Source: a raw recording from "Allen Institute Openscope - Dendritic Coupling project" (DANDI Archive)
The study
Awake head-fixed mice, free to run on a wheel, watch Gabor-patch sequences and natural movies while a dual-beam two-photon mesoscope records two depths of visual cortex at once. The project asks whether coupling between apical dendrites and somata depends on how well visual input matches predictions.

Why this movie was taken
It is one of many recordings, not chosen for what it shows, and may be uneventful. Female mouse 621603 (Rbp4-Cre;Camk2a-tTA;Ai93, 166 days old), primary visual cortex; layer 5 pyramidal neurons express GCaMP6f, which brightens when calcium rises with activity. Left panel: nominal depth 30 µm, aimed at apical dendrites. Right panel: 355 µm, aimed at cell bodies. Each panel has its own fixed contrast (gamma 0.7); a bright cell can ghost at the same spot in the other panel (crosstalk). Blank screen 0 to 9.8 s, then regular 'fixed' Gabor sequences without violations to 44.4 s: four 0.3 s images, then 0.3 s blank, every 1.5 s. Running speed is listed as 0 throughout. Motion-corrected and denoised by the authors; 10.7 Hz, 3 raw frames averaged per frame (about 0.28 s), so brief events are blurred. 160 frames; scale not recorded; orientation may be rotated or mirrored.

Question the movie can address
Does fluorescence in either plane change over time, where, and is any change related to the switch from blank screen to Gabor sequences?

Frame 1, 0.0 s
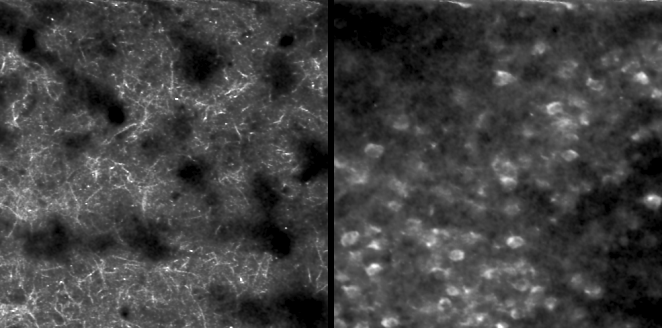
Layer 5 pyramidal neurons span the depth of visual cortex. Their basal dendrites and somata collect much of the local and feedforward input, while a long apical trunk carries a tuft up to layer 1, where top-down axons from higher areas arrive. From other work, back-propagating action potentials and dendritic calcium spikes can link the two compartments, and the project asks whether that coupling depends on whether images match predictions. Here the mouse will go from a blank screen to regular, violation-free Gabor sequences, so this movie can show onset or repetition effects but not responses to surprise.

In the superficial plane, GCaMP6f fills a mesh of thin, crossing processes with bright puncta, as expected for tuft branches. The dark gaps are probably blood vessels and their shadows. In the deep plane, many somata appear as rings because the indicator is largely excluded from the nucleus, and the haze between them probably comes from neurites and out-of-focus cells. Which tuft belongs to which soma cannot be read from these two planes.

The animal is stationary before a blank screen, so any activity now would be spontaneous. Some somata are brighter than others, but one frame cannot separate high calcium from strong expression or better focus; this is the baseline.

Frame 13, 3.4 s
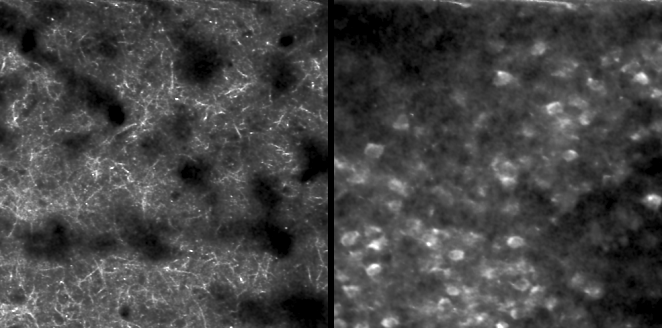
A small subset of layer 5 somata probably raised their calcium during the blank screen, while most of the population held near baseline. In the deep plane, one dim soma at mid-depth of the field, well above the dense cluster, creeps up from about 2 s and then jumps at 3.4 s; a soma at the cluster's edge jumps in the same frame. Neighbouring cells do not follow, which argues against a field-wide change in gain. With no Gabor shown and the mouse still, this would be spontaneous firing. GCaMP6f sums calcium from successive spikes, so the creep would fit a few sporadic spikes and the shared jump a burst in both cells, perhaps from a common input.

The superficial plane is not silent either. At 2.0 to 2.2 s one short segment beside the lower vessels brightens and is gone by 2.5 s, probably a brief dendritic calcium event, and no soma flares with it. At 3.4 s a few short segments are just starting to brighten as the two somata jump. Their parent cells cannot be identified, since somata may lie outside the deep plane.

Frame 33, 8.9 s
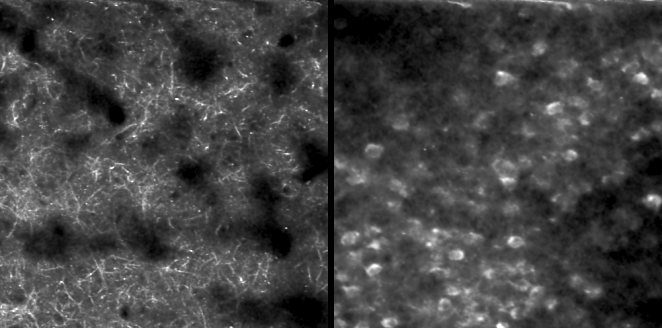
Layer 5 activity remains sparse and staggered under the blank screen, and it already includes dendritic events. At 3.6 s the two somata that had just risen peak together while four or five separate tuft segments around the edge vessel light up, all fading by about 4 s. That coincidence would fit back-propagating or dendritic spikes, though shared input to different cells is equally possible. The soma at the edge of the dense cluster then fires again, stronger, peaking at 5.0 s, and decays over the next two to three seconds, as expected while calcium is cleared. A compact spot within the cluster flares at 5.0 s and the tissue near it at 6.1 s.

Between about 6.5 and 7.3 s the haze of the deep plane brightens diffusely, perhaps pooled calcium in many neurites, although a slight focal shift could look similar. A mid-field soma flares at 7.3 s as this fades.

At 7.8 s a whole curved process beside the upper vessel lights up and is gone by 8.4 to 8.9 s, probably a branch-wide dendritic spike or back-propagating spikes. No soma flares with it. Gabors have not started, so all of this belongs to the spontaneous baseline.

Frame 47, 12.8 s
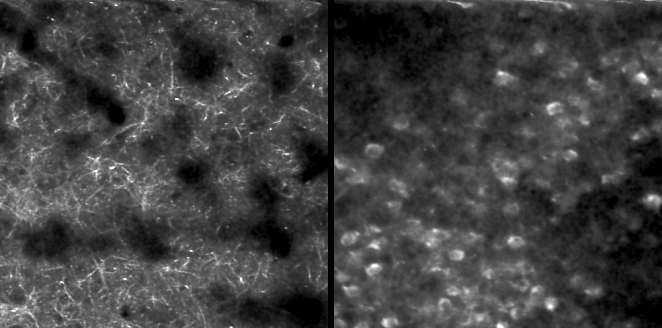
Layer 5 enters the Gabor period, and its first sequence coincides with the clearest group rise so far. One soma near the far upper side flares at 9.5 s and is already fading when the first Gabor appears, so it is spontaneous. At 10.3 s, about half a second after onset, six or seven somata rise together: one just above the dense cluster, spots and a soma along its upper margin, two along its lower margin, one at its outer edge and one in the upper field. Most peak at 10.3 to 10.6 s and fade by 10.9 to 11.2 s, with small tuft segments below the lower vessels rising beside them. The timing suits a visually evoked onset response, but one occurrence cannot exclude coincident spontaneous firing.

The clearest superficial event follows at 11.5 s, about 0.2 s into the second sequence. A thick tapering process, a branch beside it and two others below the lower vessels light up together and are back in the mesh by 12.0 s, probably parts of one tuft filled by a dendritic or back-propagating spike. No deep counterpart appears, which argues against crosstalk.

At 12.3 s a soma at the field's edge, the far upper soma and a lower-margin soma flare close together. The second sequence therefore recruits mostly different cells from the first.

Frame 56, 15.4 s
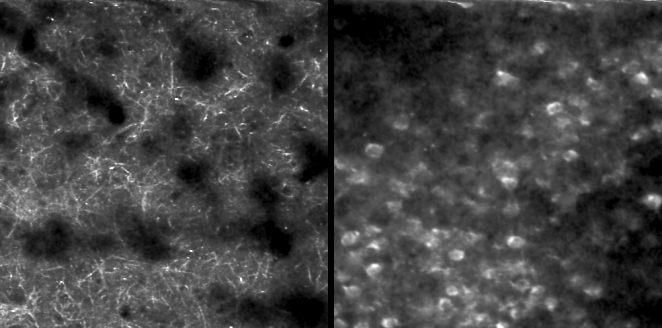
Layer 5 passes through the third and most of the fourth Gabor sequence without a clear population response, and its main changes are local declines. A soma at the lower margin of the dense cluster is past its peak and still bright at 12.8 s, clearly dimmer by 13.4 s and near baseline by 14 s. This probably reflects calcium clearance after a short burst. It began firing late in the second sequence, too early to credit to the third, and after the fourth begins at about 14.3 s it gives only a faint bump at 14.8 s.

At 13.7 s, two cells at the cluster's outer side brighten weakly for about one frame. The cells along the cluster's upper margin that brightened at 10.3 s hold steady through both sequences, which weakens the case for a reliable onset response, though rapid adaptation to repeated images could also explain it.

The tuft mesh shows no repeat of the 11.5 s multi-branch event, so that event looks sporadic and not locked to every sequence. At 15.4 s a few separate, short segments among the upper vessels begin to brighten, probably the start of another local dendritic event.

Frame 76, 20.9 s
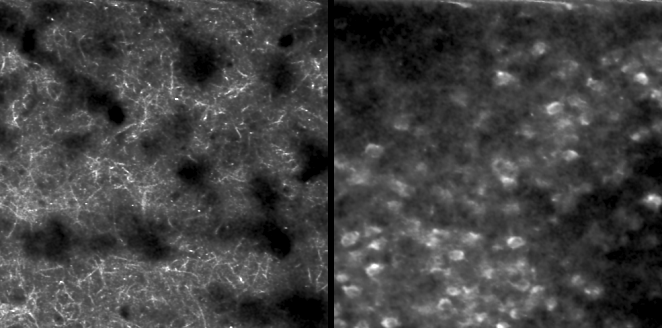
A group of layer 5 neurons fires in a staggered run during the fifth Gabor sequence, then the population settles back. Before any of that sequence's images could act, separate short tuft segments among the upper vessels peak together at 15.6 s and fade by 16.2 s, with no clear somatic partner. The strongest somatic event follows: a cell above the dense cluster leaps at 16.5 s and peaks at 16.8 s. A soma at the cluster's upper margin and one near the far upper side peak at 17.0 s, and a soma deep in the cluster at 17.3 s. The first cell clears slowly to 18.2 s, while the others are nearly back by then. Neighbouring somata hold steady, so these are probably spike bursts in separate cells linked by shared input or local connections, not a field-wide gain change.

The run starts about 0.7 s into the fifth sequence, so a response to its images is possible. However, the sixth evokes nothing comparable. In the seventh, one soma at the cluster's outer edge climbs to a peak at 19.6 s. The margin cell also took part in the 10.3 s group, at a different point in the sequence.

The tuft mesh shows no multi-branch event with the somatic run, so these bursts have no visible dendritic counterpart.

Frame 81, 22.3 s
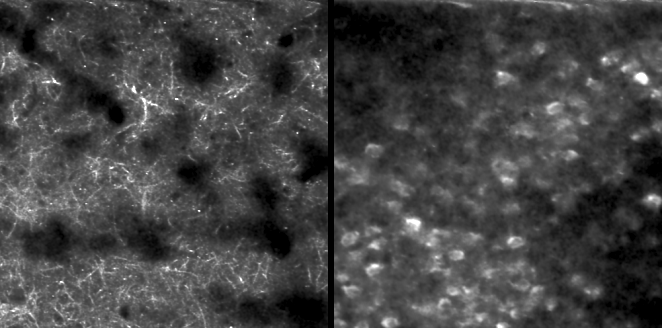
A few layer 5 neurons fire in a staggered run, and a superficial dendrite then shows a strong calcium event of its own. In the deep plane, a soma near the field's edge flares by 21.5 s, is brightest around 21.8 s and is fading by 22.3 s, the fast rise and slower decay expected of GCaMP6f after a spike burst. A nearby soma peaks at 22.1 s, while one at the dense cluster's upper margin climbs to a peak at 22.3 s. All three are already rising at 21.5 s, before the ninth sequence begins at about 21.8 s, so that sequence's first image cannot have started the run, though it could have prolonged it. The last two cells were also active together at about 10.3 and 17.0 s, at other points in the sequence, which suggests a shared input not tied to image timing.

At 22.3 s, a forking process beside the upper vessel and a separate segment across the vessel light up together, probably as parts of one tuft. A dendritic calcium spike or back-propagating spikes could explain this. The deep plane shows no matching bright shape there, arguing against crosstalk. The cluster-margin soma is active simultaneously, but coincidence cannot establish that it is the parent.

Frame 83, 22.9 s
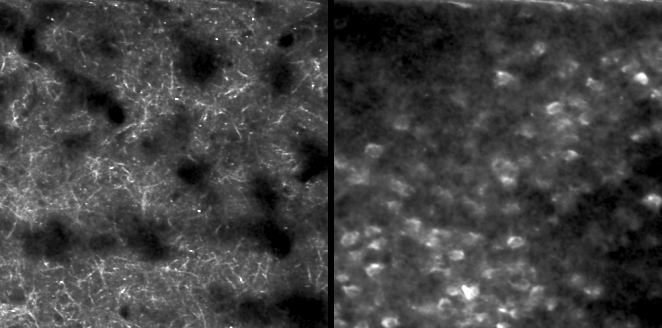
Layer 5 activity passes from one cell to another during the ninth Gabor sequence, with no population-wide rise. A soma low in the dense cluster brightens sharply by 22.6 s and is still bright at 22.9 s, probably after a spike burst. It is the cell that closed the run at 17.3 s, then about 1.5 s into a sequence and now about 0.8 s, so its firing keeps no fixed phase. A smaller cell beside it brightens too, while its other neighbours hold steady. A response to one of the first three images is possible, but cannot be separated from spontaneous firing.

The earlier participants are recovering. The cluster-margin soma falls steeply over two frames, while the cell near the field's edge fades more slowly, perhaps because it fired more.

The forked tuft event has largely vanished by 22.9 s. Thin dendrites usually clear calcium faster than somata because of their high surface-to-volume ratio, which fits this brief signal. In the tuft plane only a few small spots brighten while the new soma is active, so no clear dendritic event accompanies that burst.

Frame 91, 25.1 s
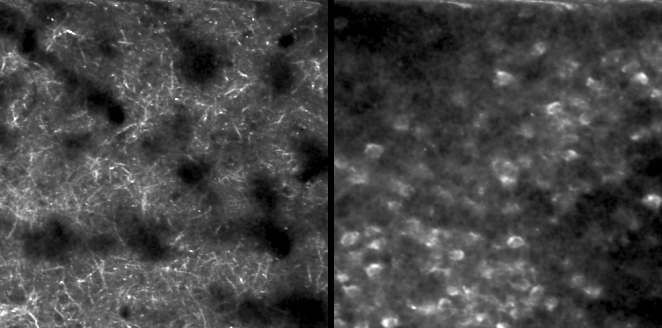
Layer 5 firing again moves between individual cells, and several superficial dendrites then brighten together. The soma low in the dense cluster falls to about half by 23.2 s and keeps only a weak residue by 24.0 s, as expected if calcium is cleared after a burst. A soma at the cluster's outer edge flares at 23.5 to 23.7 s, at the start of the tenth Gabor sequence, and decays through 24.6 s. It also fired at 19.6 s, later in its sequence, and has not flared again by 25.1 s, early in the eleventh, so sequence locking is not supported. The far upper soma brightens again at 24.3 s.

At 25.1 s a process beside the upper vessel and branches far below it light up in the tuft plane, having been quiet at 24.9 s. Dendritic calcium spikes or back-propagating spikes could explain this. The process is the one that lit up at 7.8 s under the blank screen, so it can be active without any Gabor, which weakens the suggestive onset timing. No deep shape matches these branches, which argues against crosstalk. A thin, probably neuritic, profile low in the deep cluster brightens at the same time, but a link is unproven.

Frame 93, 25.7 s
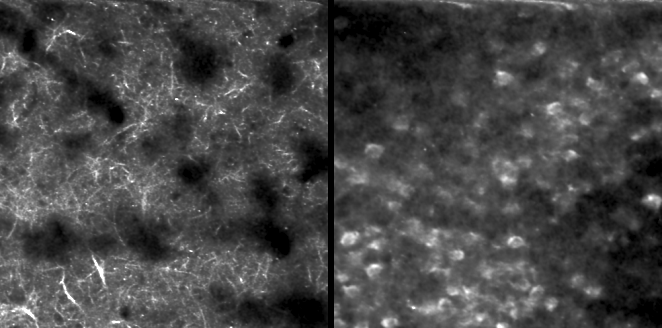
At least two groups of layer 5 tuft branches are now active on different schedules, which favours several neurons, or branches acting independently, over one tuft firing as a unit. Below the lower vessels, a thick tapering process and a separate branch beside it brighten from 25.1 to 25.4 s and are stronger still at 25.7 s. The process beside the upper vessel is instead brightest around 25.4 s and dimmer by 25.7 s. History supports the split: the lower group fired without the upper process at 11.5 s, and the upper process without the lower group at 7.8 s.

The climb over roughly half a second suggests sustained calcium entry, from repeated back-propagating spikes or a prolonged dendritic spike, plus GCaMP6f's slow rise. Larger branches should also clear calcium more slowly.

No matching shape appears at depth, arguing against crosstalk. The thin profile low in the cluster has weakened, while a soma at the cluster's outer upper edge brightens by 25.7 s, a possible but unproven partner. The haze of the deep plane is also starting to rise. The lower group peaks about 0.9 s into the eleventh sequence, against 0.2 s into the second, so it shows no fixed phase.

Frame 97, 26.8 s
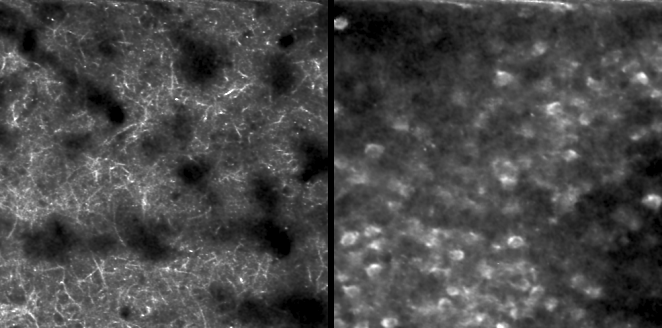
Layer 5 activity passes to a new set of branches and then new somata as the earlier dendritic event ends. The thick tapering process and its neighbour below the lower vessels dim sharply by 26.0 s and are close to the mesh level by 26.3 s, so calcium entry has probably stopped and the small dendritic volume is clearing. The soma at the cluster's outer upper edge peaks at 26.0 s, dips and brightens again at 26.5 s, so it does not simply follow those branches down.

At 26.3 s, several segments above mid-field light up together, then fade through 26.5 s, probably parts of one tuft filled by a dendritic or back-propagating spike. No matching shape appears at depth. A soma at the far upper corner of the deep plane starts to rise in that same frame, which spans the twelfth sequence's onset, and is bright by 26.5 s with a spot at the field's edge below it. A very early response to the first image is barely possible, and a single event cannot show it.

The haze of the deep plane meanwhile climbs to its highest level so far at 26.8 s, with a smaller rise in the tuft mesh. Pooled neurite calcium could cause this, but a slight focal or brightness change could too, since many cells brighten a little at once.

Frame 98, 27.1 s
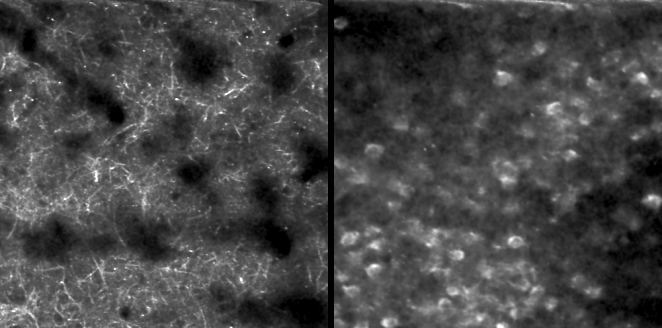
Layer 5 calcium is clearing from the soma that flared as the twelfth sequence began, while a new piece of the tuft becomes active. The soma in the far upper corner of the deep plane falls to less than half its peak by 27.1 s, so its firing has probably stopped or slowed sharply after a short burst. A spot at the field's edge below it and a soma at the dense cluster's upper margin also dim. Part of this decline is shared, because the haze of the whole deep plane drops in the same step. Ending pooled neurite activity or a slight focal change could produce that, so only the corner soma and the edge spot, which fall far more than their surroundings, clearly reflect their own calcium.

In the superficial plane, three short segments around mid-field brighten together between the two frames, probably pieces of one tuft crossing the plane and filled by a dendritic or back-propagating spike. A smaller spot below the lower vessels, bright at 26.8 s, is already fading. None has a matching shape at depth, which argues against crosstalk. The mid-field event comes about 0.8 s into the sequence, but a single occurrence cannot tie it to an image.

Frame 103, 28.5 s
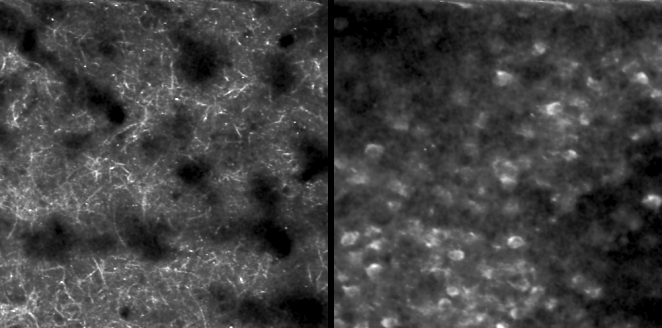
A layer 5 soma that is almost invisible at rest fires briefly, then activity drops back toward baseline. In the dark zone beside the dense cluster, this soma emerges as a grainy disc by 27.4 s, persists at 27.7 s and has nearly vanished by 27.9 s. Its sharp rise and quick loss fit a short spike burst, and its low baseline suggests that dim areas also contain labelled cells that are simply quiet. It flares around the twelfth sequence's last image and does not return after the thirteenth begins at about 27.8 s.

A bright soma in the upper mid-field strengthens modestly at 28.2 s and eases by 28.5 s. An onset response is possible, but the surrounding cells do not join it.

In the tuft, the thick mid-field segment stays bright at 27.4 s and is back near mesh level by 27.7 s, as expected when calcium entry into a small compartment stops. The tuft shows no clear new event with either soma. The far upper-corner soma continues fading, consistent with residual calcium clearance.

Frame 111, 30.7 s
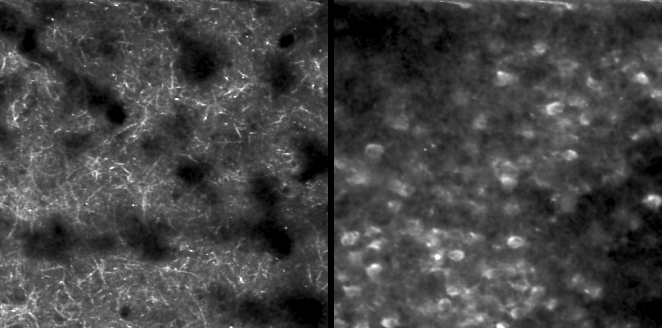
A group of layer 5 tuft branches fires together for the third time in this movie, again briefly. The thick tapering process below the lower vessels and the branch beside it light up together at 28.8 s and are back near mesh level by 29.3 s, the branch clearing first. They were also active together at 11.5 s and, for longer, at 25.4 to 25.7 s. Their repeated co-activation makes a shared parent dendrite or common input more likely, with calcium entering through a dendritic spike or back-propagating spikes. The three peaks come about 0.2, 0.9 and 1.0 s into their sequences, which gives no consistent phase. No matching shape or clear somatic partner appears at depth.

Later, a soma near the border of the dark zone brightens weakly at 29.9 s. A compact profile beside a ring-shaped soma in the dense cluster flares by 30.4 s and stays bright at 30.7 s. It also flared under the blank screen at 5.0 s, so it does not need a Gabor to be active. It is much smaller than its neighbour, so it is probably an apical trunk of a deeper neuron crossing the plane, though a partly sectioned soma is possible. The adjacent soma stays steady, and the tuft mesh shows no accompanying event.

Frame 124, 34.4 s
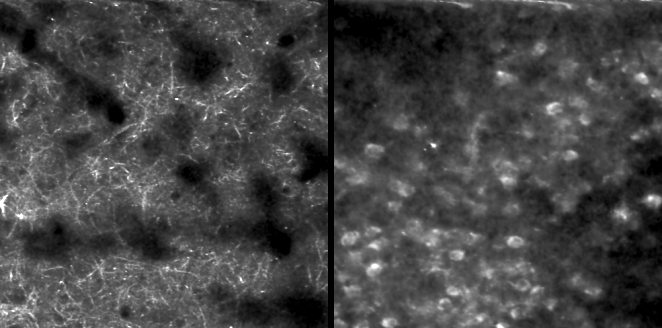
Layer 5 activity moves from a small group to single cells, with one near-simultaneous dendrite and soma pairing. As the compact profile in the cluster fades, a ring-shaped soma at the cluster's outer edge flares to a solid disc at 31.3 s, joined within a frame by a soma in the upper field and two weaker cells, while the deep haze briefly rises. The disc is near baseline by 31.8 s, suggesting a short burst about 0.5 s into the fifteenth sequence, although it does not flare at the next two onsets.

At 32.4 s, branches beside the mid-field vessel light up as a soma at the edge of the dark zone flares. The branches are dim by 33.0 s and the soma fades more slowly. Their different positions and shapes argue against crosstalk; shared timing makes coupling plausible but unproven. A mid-depth soma then flares at 33.2 s, peaks at 33.5 s and is fading by 33.8 s.

At 34.4 s, a thick branch at the tuft plane's edge, a different soma in the dark zone, a small spot and a faint elongated process, probably an obliquely cut apical trunk, are all active. Since they light up about 0.6 s into the seventeenth sequence, a visual response is possible, but earlier sequences recruited other participants.

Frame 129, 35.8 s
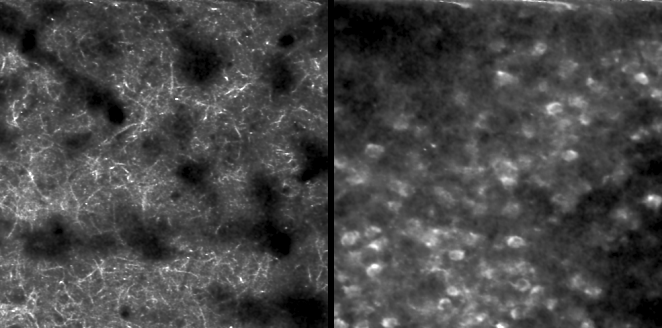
The layer 5 compartments active at 34.4 s now recover together, with thin processes generally leading the soma. The thick branch at the tuft plane's edge is much dimmer by 34.6 s and back in the mesh by 34.9 s. The dark-zone soma falls by 34.9 s but then levels off as a faint patch, still above its level before the burst. Calcium entry has probably stopped in the dendrite, with faster clearing because of its higher surface-to-volume ratio, while occasional spikes or slow clearance may hold the soma slightly raised. The small deep spot and the elongated process, probably an apical trunk, also fade. Their shared decline fits one brief episode, but indicator kinetics alone would make unrelated cells fade similarly.

The eighteenth sequence begins at about 35.3 s. By 35.8 s, roughly the phase at which the previous group was active, none of its members has flared again, which weakens locking to that point in the sequence. Instead, a soma at the lower field edge brightens from 35.5 s, a thin tuft segment near the earlier branch flares at 35.8 s, probably a local dendritic event, and the deep haze rises diffusely. The haze may be pooled neurite activity or a small focal change.

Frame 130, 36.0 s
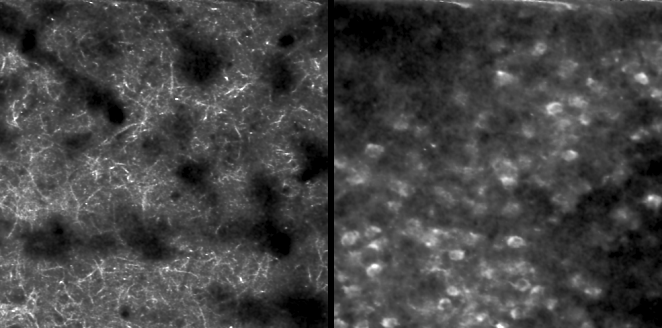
Layer 5 falls back toward baseline about 0.7 s into the eighteenth Gabor sequence, with no new strong somatic burst or multi-branch tuft event. The thin tuft segment that flared at 35.8 s loses most of its signal by 36.0 s, as expected when calcium entry into a fine branch stops, and the soma at the lower field edge dims to about half. The deep haze also drops in this step. Pooled neurite calcium ending or a slight focal change could explain that, and a fall this quick means the rise before it was no lasting response to these images.

The bright ring-shaped somata in and around the dense cluster keep nearly the same brightness and outline. Their steady signal therefore probably reflects resting calcium, strong expression or good focus, not a fresh response. The dark-zone soma active at 34.4 s stays slightly raised but does not flare again, so its activity still shows no sign of repeating with each sequence.

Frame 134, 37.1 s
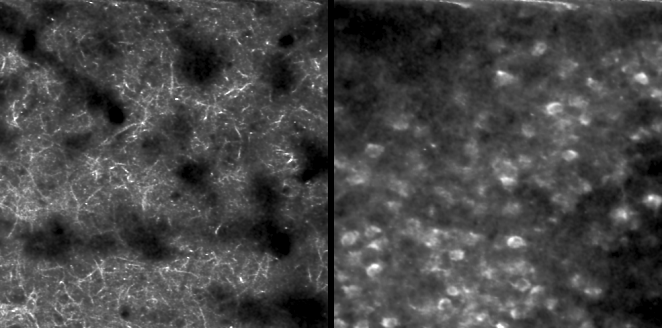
A layer 5 soma and several superficial branches become active together about 0.3 s after the nineteenth Gabor sequence begins. The soma, in the dark zone, is the one that fired at 34.4 s. It stays a dim disc through 36.9 s and then brightens abruptly by 37.1 s, probably after a spike burst. A thin process running from it through darker tissue also becomes visible, so calcium has probably risen in one of its dendrites as well.

In the tuft plane, forked segments beside the vessel near the edge and a curved branch at mid-field strengthen in the same frame, while a short segment appears near the lower vessels. They could belong to one tuft or to several cells sharing input. None of them took part when this soma fired at 34.4 s; a branch at the opposite edge did. The fork's sharp, thin shape, away from the soma's position, argues against a somatic ghost. One averaged frame cannot show whether soma or dendrites led, and their link is unproven.

Most other somata hold steady. The timing allows an onset response in this small group. The soma fired in the seventeenth sequence and not in the eighteenth, so any such response is unreliable.

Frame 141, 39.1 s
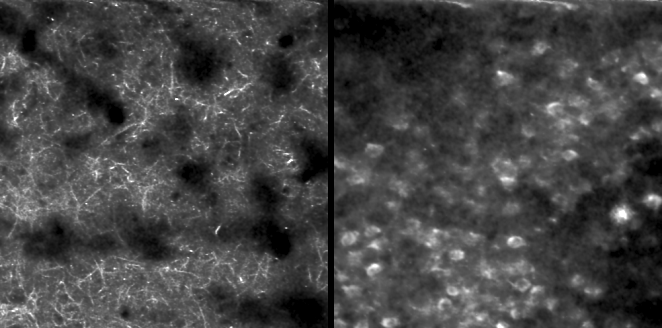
The dark-zone layer 5 neuron fires two bursts about 1.4 s apart, and some of the same tuft branches accompany both, this movie's best evidence so far for soma-tuft coupling. Its soma and attached process peak at 37.4 s, as the forked segments by the edge vessel, the curved mid-field branch and the short segment near the lower vessels also light up. The branches fall to about half by 37.7 s, while the soma fades more slowly to 38.5 s. At 38.8 s the soma flares again, with weaker returns of the fork and short segment; it is still bright at 39.1 s. The soma's smaller burst at 34.4 s left these branches dark, so their signal grows with the size of the somatic rise. In V1 layer 5, small somatic events are indeed the ones most often lost on the way to the tuft (PMC6974354). Shared input to separate cells remains possible. The soma itself leaves only a faint same-spot trace in the tuft plane, compatible with weak crosstalk, which cannot create the fork elsewhere.

All three bursts fall 0.5 to 0.6 s into a sequence, but the eighteenth was skipped, so locking is unproven. Elsewhere, an edge soma at 37.7 s and a mid-depth soma at 38.5 s flare, and the deep haze rises unevenly.

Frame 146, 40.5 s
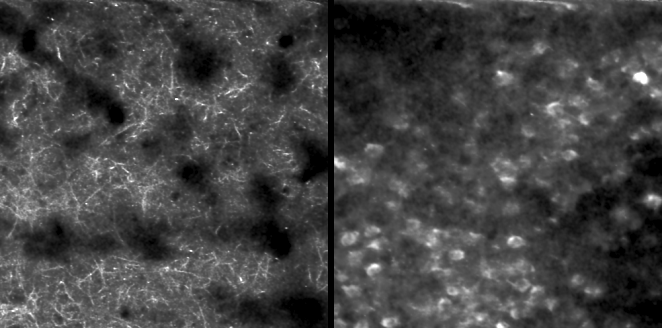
The dark-zone layer 5 neuron recovers from its second close burst and does not fire again, which weakens the case for sequence locking. Its soma loses much of its brightness by 39.4 s, then fades more slowly to a faint disc by 40.2 s, as expected if spiking stopped and calcium was cleared. The fork by the edge vessel and the short segment near the lower vessels dim over the same period, so the possible soma-tuft pairing extends to recovery, though indicator decay alone could make unrelated compartments fade alike.

The thin, probably neuritic, profile low in the dense cluster flares from 39.4 s and peaks at 39.7 s, before the twenty-first sequence begins at about 39.8 s. It also flared at 25.4 s, early in a sequence, so it keeps no fixed phase. Neither the dark-zone soma nor its branches has flared again by 40.5 s, past the phase of their earlier peaks.

Instead, the soma near the far upper side jumps to a solid disc at 40.5 s, probably after a spike burst, and a cell at the opposite edge brightens with it, a pair that also flared together at 12.3 s. In the tuft plane one thick segment beside the upper vessel lights up in that frame, with no deep shape beneath it. Most somata hold steady.

